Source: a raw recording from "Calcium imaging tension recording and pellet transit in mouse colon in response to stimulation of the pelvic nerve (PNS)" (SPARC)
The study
The authors stimulate the pelvic nerve of excised adult mouse colon, perfused with oxygenated Krebs-Ringer solution at 35 degrees, to determine the effects on colonic motility. They use calcium imaging, tension recording and pellet transit.

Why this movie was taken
It is one of many recordings of the middle colon, made in mice with GCaMP in cholinergic neurons, nitrergic neurons or interstitial cells of Cajal, to record calcium transients and movement; it was not selected for what it shows. Here GCaMP6f is in cholinergic myenteric neurons and GCaMP3 is widely expressed, muscle included. Both appear in one grey channel (brighter when calcium rises), so brightness alone does not identify a cell type. The view is widefield, gamma 0.8, with one fixed contrast. There are 479 frames, each the mean of 5, covering about 120 s (about 0.25 s per frame) if 0.05 in the file name is seconds per raw frame. Stimulation is 20 Hz for 10 s; its onset is not clearly stated. Averaging hides single pulses. Scale is uncertain (the file name has 20x and 1.117). Movement, focus change and bleaching are uncorrected.

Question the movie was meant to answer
Do calcium signals or tissue movement in the middle colon change around pelvic nerve stimulation, and if so where, when and for how long?

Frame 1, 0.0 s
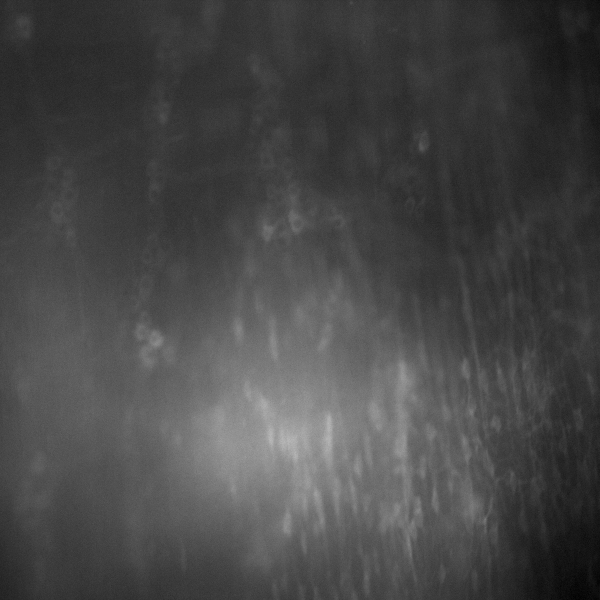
The middle colon moves its contents by coordinating two muscle layers through the myenteric plexus, a network of ganglia lying between them. In this plexus, cholinergic neurons generally excite muscle by releasing acetylcholine, nitrergic neurons relax it, and interstitial cells of Cajal help pace it. The pelvic nerve brings parasympathetic fibres from the lumbosacral cord, which are known to activate myenteric neurons through nicotinic synapses. Stimulating it tests whether that input reaches this stretch of gut and drives neurons, muscle or both.

Chains and clusters of rounded cells with dim centres are probably myenteric neurons in ganglia, since GCaMP is largely excluded from the nucleus. Nearby, many slender, parallel, spindle-shaped cells are probably smooth muscle, although interstitial cells could look similar. They run roughly along the ganglionic chains; mouse colonic ganglia usually lie along the circular muscle, so these may be circular fibres.

A few neurons and spindle cells outshine their neighbours, but one frame cannot separate raised calcium from stronger indicator expression. The broad glow around the spindle cells is mostly uneven illumination, because other recordings from this set-up have it in the same place. This is the starting reference; whether the wall is quiescent or already active remains to be seen.

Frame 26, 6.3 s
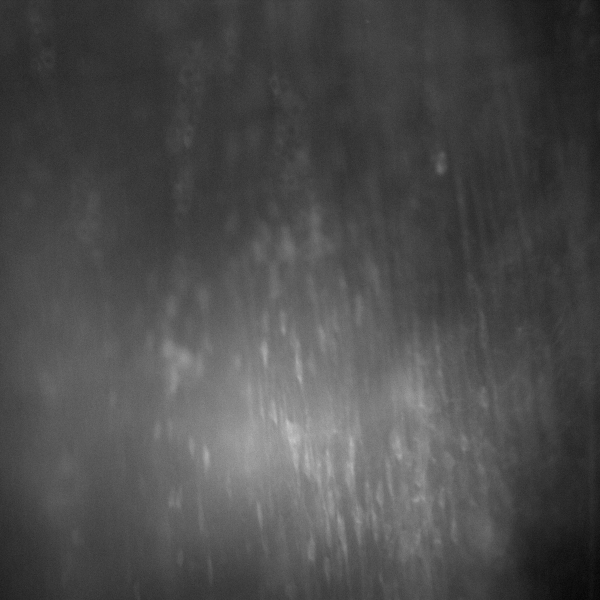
The muscle layer is already rhythmically active: a band of calcium activity sweeps across the spindle cells, perpendicular to their long axis. The activity present at the start withdraws toward the right-hand cells and is nearly gone by 3 s. A new band lights cells on the opposite side by 4.3 s, reaches the middle by 5.3 s and the right-hand cells by 6.3 s, while the left side dims again. The first frame therefore caught a wave partway, and the two are roughly 6 s apart.

If these are circular fibres, the wave travels along the colon's length. Slow waves paced by interstitial cells could produce this, though nerve-driven activity is not excluded. As the second band crosses, the ganglia shift along the fibres and sideways, probably because the muscle contracts. Neurons stay recognisable while the muscle is dark, so focus loss alone is an unlikely cause. They show no clear rise, and later blurring limits that reading. With the first wave already under way at the start, nothing here ties this activity to the pelvic nerve.

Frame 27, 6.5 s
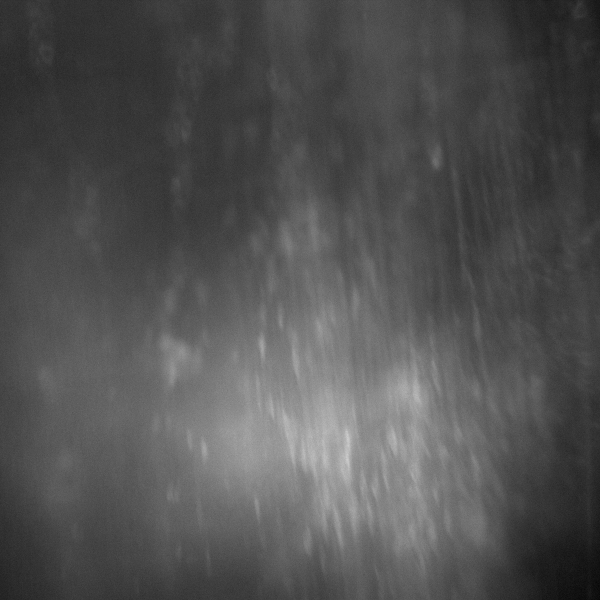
The second calcium wave is still engaging muscle in the middle and right of the field, and the wall is moving as it does so. Over a quarter of a second, spindle cells near the middle brighten modestly as a group, as does a patch to their right. Coordinated activation fits electrically coupled muscle, although cells shifting in and out of focus probably contribute, since fine detail blurs at the same time.

Ganglia and spindle cells move together along the fibre axis, so the wall is being pulled as a sheet, probably by circular muscle shortening partly outside the view. Cells on the right also shift leftward more than those on the far left, which hints at slight shortening across the fibres. Longitudinal muscle could cause this, but tilt of the wall could mimic it. The neurons move without clearly brightening, so this step gives no evidence of a neuronal response or of nerve stimulation.

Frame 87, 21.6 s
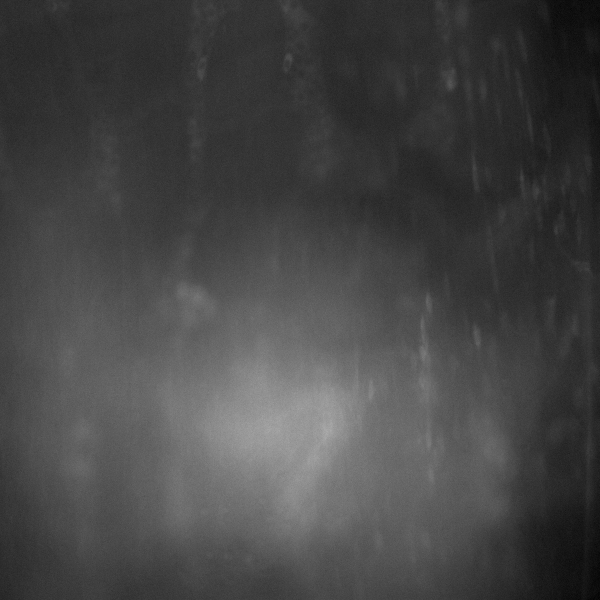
The muscle keeps cycling between calcium waves and near silence, which strengthens the case for a pacemaker-driven rhythm. After the second wave dies away by 9.0 s, a third engages spindle cells in the left and middle at 11.5 s and reaches the right by 14.1 s. The muscle is mostly dark at 16.6 s; a fourth fills the middle at 19.1 s and survives only in right-hand cells at 21.6 s. Spacing stays near 6 to 7 s, always in the same direction.

Some active cells at 19.1 s look thin and branched, so interstitial cells may be firing alongside muscle. The broad glow persists between waves, so most of it is not wave activity.

Ganglia are displaced along the fibres as each wave crosses the middle, then return, consistent with rhythmic contraction. By 21.6 s they have moved farther the other way, perhaps pulled by muscle elsewhere. Their neurons show no clear calcium rise, and the steady rhythm gives no sign of a pelvic nerve response.

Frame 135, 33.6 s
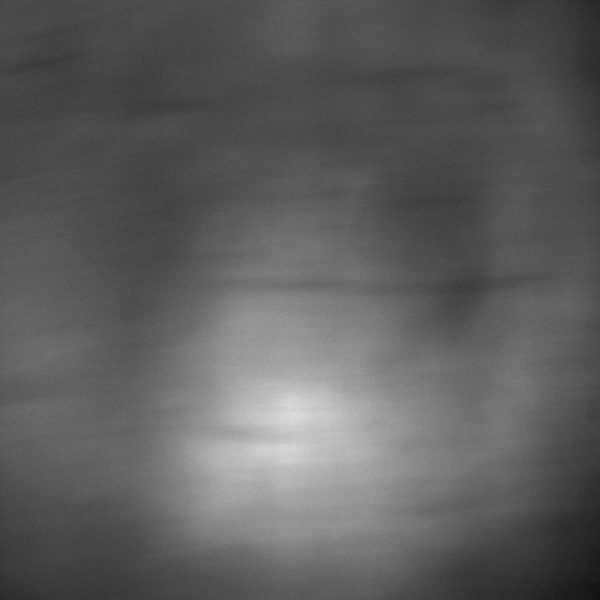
The rhythm continues for one more ordinary cycle, then gives way to a much stronger contraction. The fifth wave engages left-hand muscle at 23.6 s, the middle at 25.6 s and the right at 27.6 s. The sixth starts on time at the left by 29.6 s, but at 31.6 s it fills the middle with a dense, brighter sheet of active fibres, suggesting more muscle recruited or larger calcium rises per cell.

From about 32 s the whole wall is hauled leftward along the colon, already by about a fifth of the field at 33.6 s, so fast that it smears. Lines and dark creases perpendicular to the circular fibres appear, so longitudinal muscle, here or in a neighbouring segment, is probably contracting. The diffuse glow rises across the field, consistent with raised calcium, but tissue moving closer or out of focus could contribute.

Excitatory drive superimposed on the pacemaker rhythm would explain this. Three other recordings with the same mice and stimulus show a similar haul within a few seconds of this time, which favours pelvic nerve drive over a chance spontaneous complex. A central ganglion looks brighter at 31.6 s, yet active muscle overlaps it, so neuronal firing is not yet shown.

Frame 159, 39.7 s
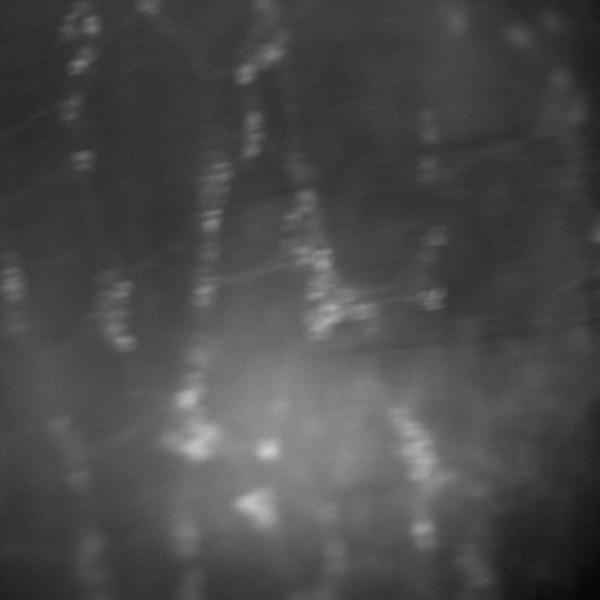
Myenteric neurons light up across the field while the wall, fully hauled, swings back. The leftward slide ends near 35.5 s, about a third of the field from where it began. As focus returns, rounded cells in almost every ganglion stand out by 36 to 37 s and stay bright to 39.7 s. Between 38.7 and 39.7 s the diffuse signal falls almost to its resting level, yet the neurons remain far brighter than at rest. They are blurred then, so neither muscle glow nor sharper focus can explain it. Widespread cholinergic firing is the best reading; in other work colonic motor complexes involve a synchronised, prolonged burst of calcium transients in many myenteric neurons (PMC4639702).

The muscle is still engaged for most of this time. Diffuse signal climbs in rapid small pulses to about 1.6 times rest at 37 to 38.5 s, with fine fibres resolved at 35.6 s and no travelling band, then drops. That drop may be a pause between two phases of contraction, or inhibition, although focus also shifts.

From about 36 s ganglia travel rightward by a third of the field, as expected if the pull is released. One ganglion is extra bright at 37.7 to 38.7 s because it crosses the fixed bright patch.

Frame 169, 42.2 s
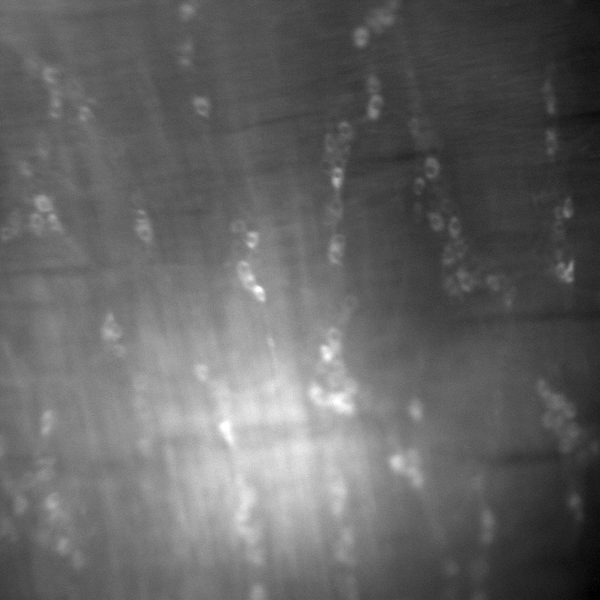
The neurons reach their brightest while muscle re-engages and the displaced wall slows. Ganglia travel on for another fifth or so of the field, roughly half as fast by the end, while keeping their spacing, so this is a nearly rigid shift. The same ganglion that was a faint honeycomb at 30.6 s now stands nearly three times as far above its surroundings, at 41.2 s while the local glow is still close to its resting level and again when sharp at 42.2 s. Focus and muscle glow therefore cannot account for the rise, and widespread neuronal calcium elevation is well supported.

Diffuse signal stays low until about 41 s, then fine fibres along the ganglionic chains brighten together across the left and middle between 41.7 and 42.2 s, while the right stays dim. Tissue moves little during that jump, so muscle calcium is probably rising, though sharper focus and uneven illumination exaggerate it. With neurons already active beforehand, excitatory motor drive is a more likely cause than an ordinary pacemaker wave.

Neurons now resolve as rings with dim nuclei, supporting their identity. Their rise fits pelvic nerve drive, but the stimulus is not marked, so the trigger is inferred.

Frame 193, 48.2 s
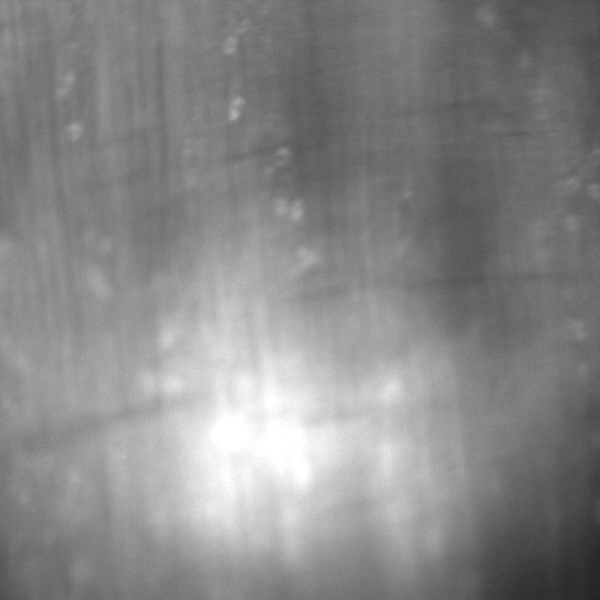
The circular muscle enters a strong, sustained contraction. The fibre activity at 42.2 s spreads to the right by about 44 s, but the left does not dim behind it as in an ordinary wave. Instead signal climbs everywhere, to nearly twice its resting level by 48.2 s, so muscle calcium is probably held high by continuing excitatory drive; focus and tilt may add to it. As it climbs, ganglia along the same chains draw together by about 8% between 42 and 46 s and stay there, the clearest sign that circular muscle is shortening and holding.

The glow also pulses across the whole field about every 0.75 s, far faster than the earlier rhythm. In other work, myenteric neurons and muscle fire together at about 2 Hz during motor complexes (PMC7418536); frames come only four a second here, so the true rate could be faster than it appears.

From 44 s the sheet slides leftward by about a quarter of the field, with sideways spacing little changed. Neurons remain brighter than at rest but stand out less as the muscle glow rises and the wall blurs. Sustained muscle drive after widespread neuronal activation fits a neurogenic response, probably to the pelvic nerve.

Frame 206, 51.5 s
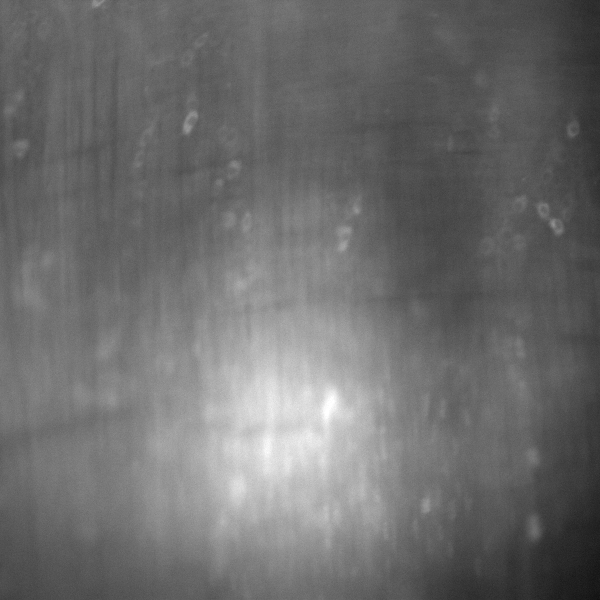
The contraction reaches its peak. Signal across the field tops out at about 49 to 49.5 s, twice its resting level and the highest of the recording so far, then begins to fall by 51.5 s. Ganglia along the fibres stay close together, so circular muscle is holding its shortening. Field-wide pulses continue about once a second, which fits repeated excitatory bursts better than a wave spreading from cell to cell.

Slender right-hand muscle cells light up at 50.5 to 51.0 s, but activity peaks at nearly the same time across the field. With focus sharpening too, it cannot be called another left-to-right pacemaker wave.

Ganglia move another twelfth or so of the field leftward and slightly along the fibres, with spacing nearly preserved, as the slide brakes almost to a stop. Neurons are still brighter than at rest, though well below their best at 42 s.

A small cell or pair in a middle ganglion becomes distinct between 50.5 and 51.0 s and remains visible at 51.5 s. It lies outside the bright patch while neighbouring neurons change little, so it may be firing independently, though local refocusing could mimic it.

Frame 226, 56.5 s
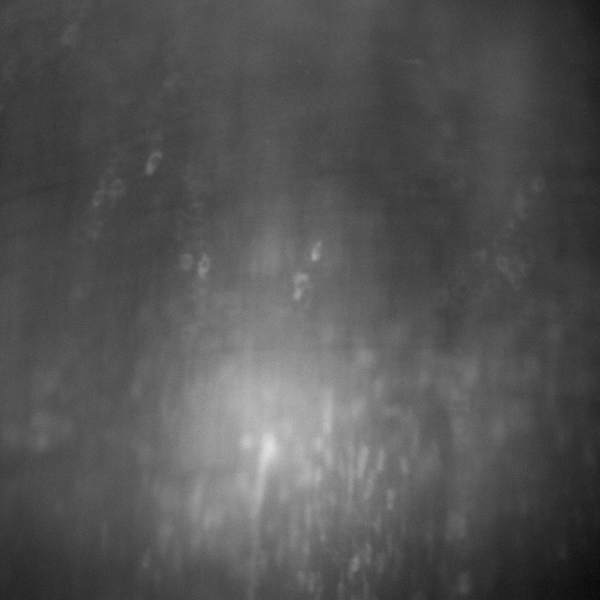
The contraction begins to wane, in strong pulses, while the wall is carried along the circular fibre axis. After a sharp dip at 52.2 s, signal flashes across the whole field roughly once a second, with the largest peak at 55.7 s. Each pulse is shared by left and right at once, so a common neural drive is more likely than a wave travelling through coupled muscle. Slender cells right of the middle stand out at 55.7 s and outlast the rest at 56.5 s; the pacemaker rhythm may contribute to these, but sharper focus exaggerates them and no clear left-to-right sweep is resolved.

Ganglia finish their leftward slide by about 55 s, then hold or drift back slightly. From 52.2 s they also move along the fibres by nearly a twelfth of the field. Their spacing barely changes, so the local shortening is being held while circular muscle outside the view probably pulls this stretch.

Neurons fade toward their resting contrast by 56.5 s, while muscle signal remains raised. The candidate firing cell fades as its ganglion blurs at 54.0 s and returns as the ganglion sharpens, so refocusing explains its brightening better.

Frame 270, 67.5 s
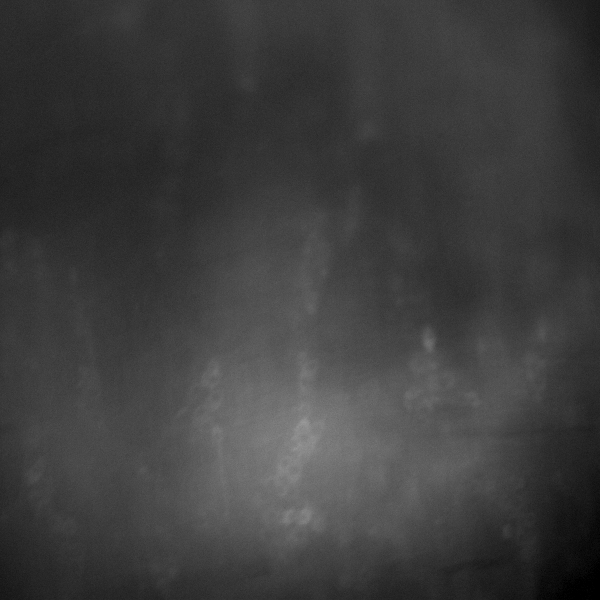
The contraction dies away in a train of slow pulses and the circular muscle re-lengthens. Signal flashes across the whole field about every 1.2 to 1.4 s, with fibres over left and middle lighting together at 59.2, 60.8, 64.3 and 65.5 s. Each flash falls back within about a second, and the peaks shrink as the background sinks. The lengthening interval suggests that excitatory bursts are slowing as the motor response ends, although pacemaker activity could contribute. No travelling band is resolved.

Ganglia along the fibre axis move apart by about a tenth between 58.5 and 67.3 s, reversing the shortening seen during the contraction, while sideways spacing changes much less. At the same time the sheet slides rightward by over a third of the field and along the fibres by about an eighth, so pull or recoil from neighbouring gut is added to local relaxation.

A ganglion of ring-shaped neurons is carried in from the left, so its appearance is not activation. Resolved neurons are now as faint as before the contraction. One stays bright throughout, suggesting strong indicator expression rather than firing.

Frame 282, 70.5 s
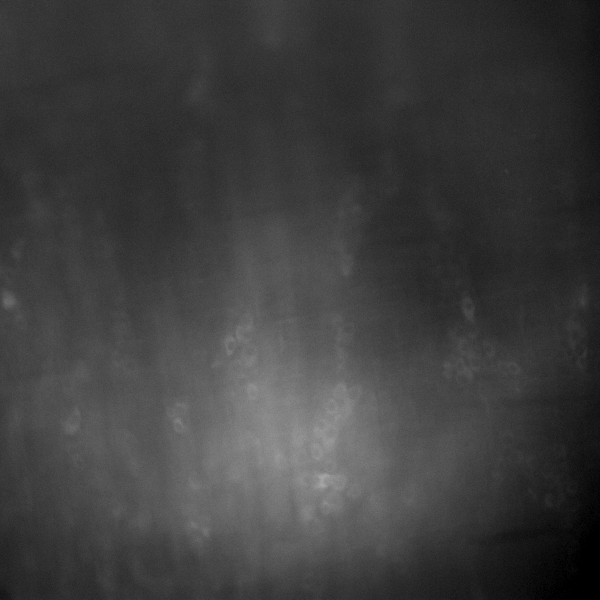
The pulses of the long contraction have faded, and muscle begins to brighten again from a low level. A last weak flash passes at 68.3 s and diffuse signal falls to its lowest since the contraction began by about 69 s. Then parallel fibres along the ganglionic chains brighten on the left by 70.0 s and across the left and middle by 70.5 s, while the right stays dim. This left-sided start resembles the waves before the contraction, so the pacemaker-like rhythm may be returning, though no band has yet crossed the field.

Around 68.0 to 68.5 s, faint striations run nearly perpendicular to these fibres and then fade, probably longitudinal muscle or surface folds passing through focus. Some of the later fibre brightening may therefore be circular muscle coming into focus.

Ganglia drift about a sixteenth of the field both rightward and along the fibres, still mostly carried as a sheet. The right-hand bright neuron dims into a ring as neighbours sharpen; falling calcium is possible, but refocusing and dimmer surroundings fit too, weakening my claim that its brightness was constant. No sign of widespread neuronal activation remains.

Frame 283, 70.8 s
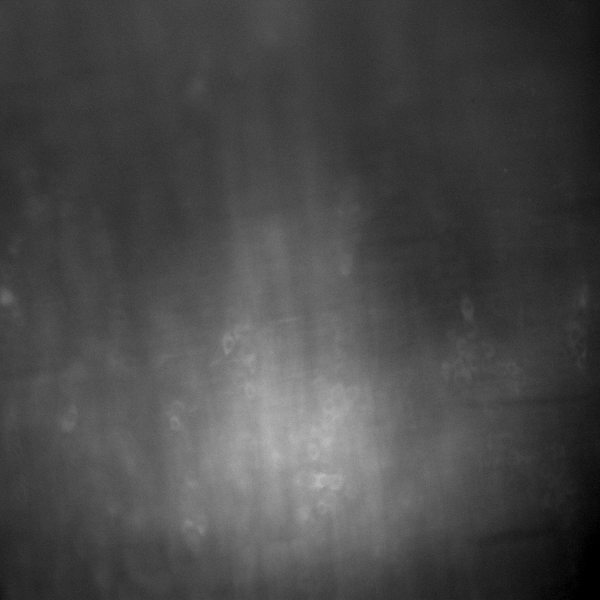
The muscle's calcium rise strengthens sharply. In a quarter of a second the middle brightens broadly, in streaks along the circular fibre axis, while the left gains less and the far right stays dim. So abrupt and shared a rise resembles the field-wide flashes of the fading contraction, although its left and middle start would also suit a returning pacemaker wave. Defocus would mainly spread light rather than raise it over so wide an area, so the rise is probably calcium flooding many coupled muscle cells at once, amplified by the fixed bright patch.

The wall has barely begun to respond: ganglia shift leftward by only about a hundredth of the field, slightly more in the lower middle than on the right. Contraction typically lags calcium, so more movement may follow. Neurons in the middle ganglion lose contrast against the glowing muscle rather than flaring, so this pulse gives no evidence of neuronal firing.

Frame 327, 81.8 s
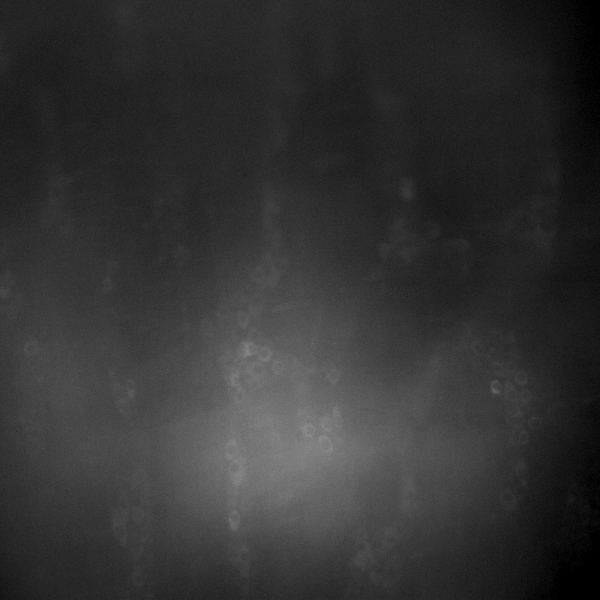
The travelling rhythm returns as the wall swings back along the colon. The flash near 71 s fades to mottled activity that reaches cells on the right by about 72 s. Muscle is quiet at 74.6 and 76.3 s, then a second band starts on the left near 77 s, brightens the middle at 78.1 s and reaches the right by about 79 s. It comes about 7 s after the last peak and in the usual direction, so an ordinary pacemaker-like wave has resumed.

Ganglia move by over a fifth of the field along the fibres, fastest just after each brightening, as expected if contraction lags calcium. The left travels slightly farther than the right, suggesting mild shear or tilt. From 74.6 s they also slide leftward by over an eighth of the field, slowly and smoothly, probably settling after the long contraction.

A bright pair in the middle ganglion remains its brightest cells throughout, favouring strong indicator expression over firing. Other neurons are resolved as faint rings, which shows that sharp focus alone does not make ganglia bright.

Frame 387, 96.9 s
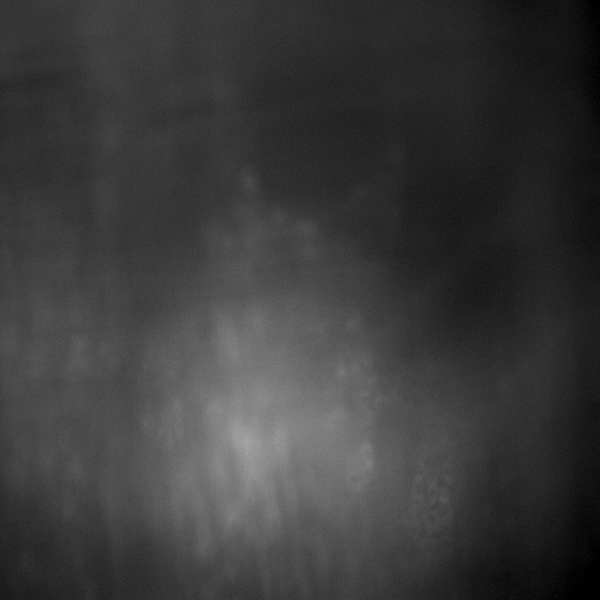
The muscle keeps its pacemaker-like rhythm, then the wall is suddenly pulled along the colon. Streaks cross from left to right at about 83 to 86 s; another wave engages the middle and right at about 92 s and is gone by 94.4 s, and a third fills the left and middle at 96.9 s while the right stays dim. Spacing is about 6 to 7 s.

Ganglia travel leftward by about a quarter of the field, slowly until 94.4 s, then more than three times faster. The fast part is not smooth: a sharp tug peaks at about 96 s, too brief for the usual rocking and directed along the colon. Longitudinal muscle here, or active gut nearby, is probably pulling. They also rock along the fibres, as expected if circular muscle contracts with each wave. The tug coincides with a bright, blurred sheet of fibres, so stronger muscle recruitment is possible.

A neuron at the edge of the right-hand ganglion outshines its neighbours at 94.4 s, having been a faint ring. Firing is possible because muscle is dim there, but refocusing fits too. No widespread neuronal rise accompanies this change.

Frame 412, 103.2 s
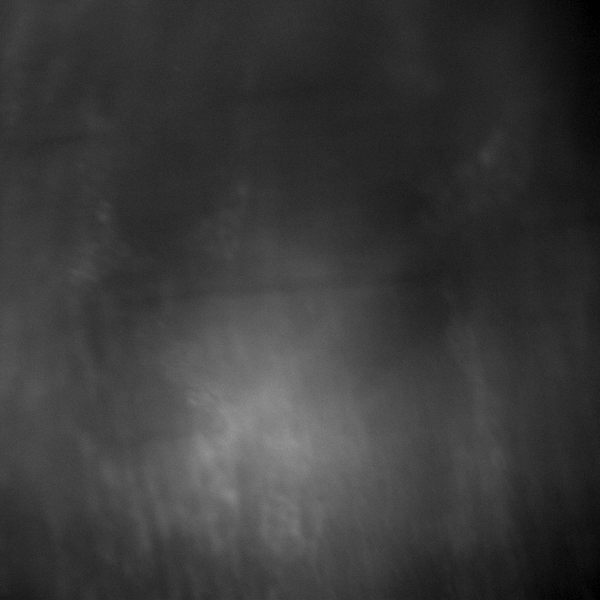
The wall is hauled along the colon in jerks while muscle fires faster than its pacemaker rhythm. Oblique fibres brighten across the middle and into the right at 97.9 s, crossing the field in about a second rather than the usual two to four, then fade by 99.9 s, supporting the stronger recruitment I suspected. Ganglia are tugged leftward at about 97.4, 99.2, 100.9 and 101.9 s, one to two seconds apart, and partly recover between tugs. Diffuse signal pulses at 101.7 and 102.7 s, and fibres brighten again along the lower left and middle at 103.2 s. Such rapid, repeated pulls suggest bursts of excitation to longitudinal muscle, here or in neighbouring gut, rather than slow waves alone.

Ganglia also shift along the fibres by almost a tenth of the field by about 99.9 s, then reverse, as circular muscle contracts and relaxes with the wave. In total they go leftward by about a fifth of the field, stopping near 102.5 s, while another ganglionic strand enters from the right.

Rounded cells stand out on the right at 98.9 s, but defocus blurs them, so neuronal firing is not established.

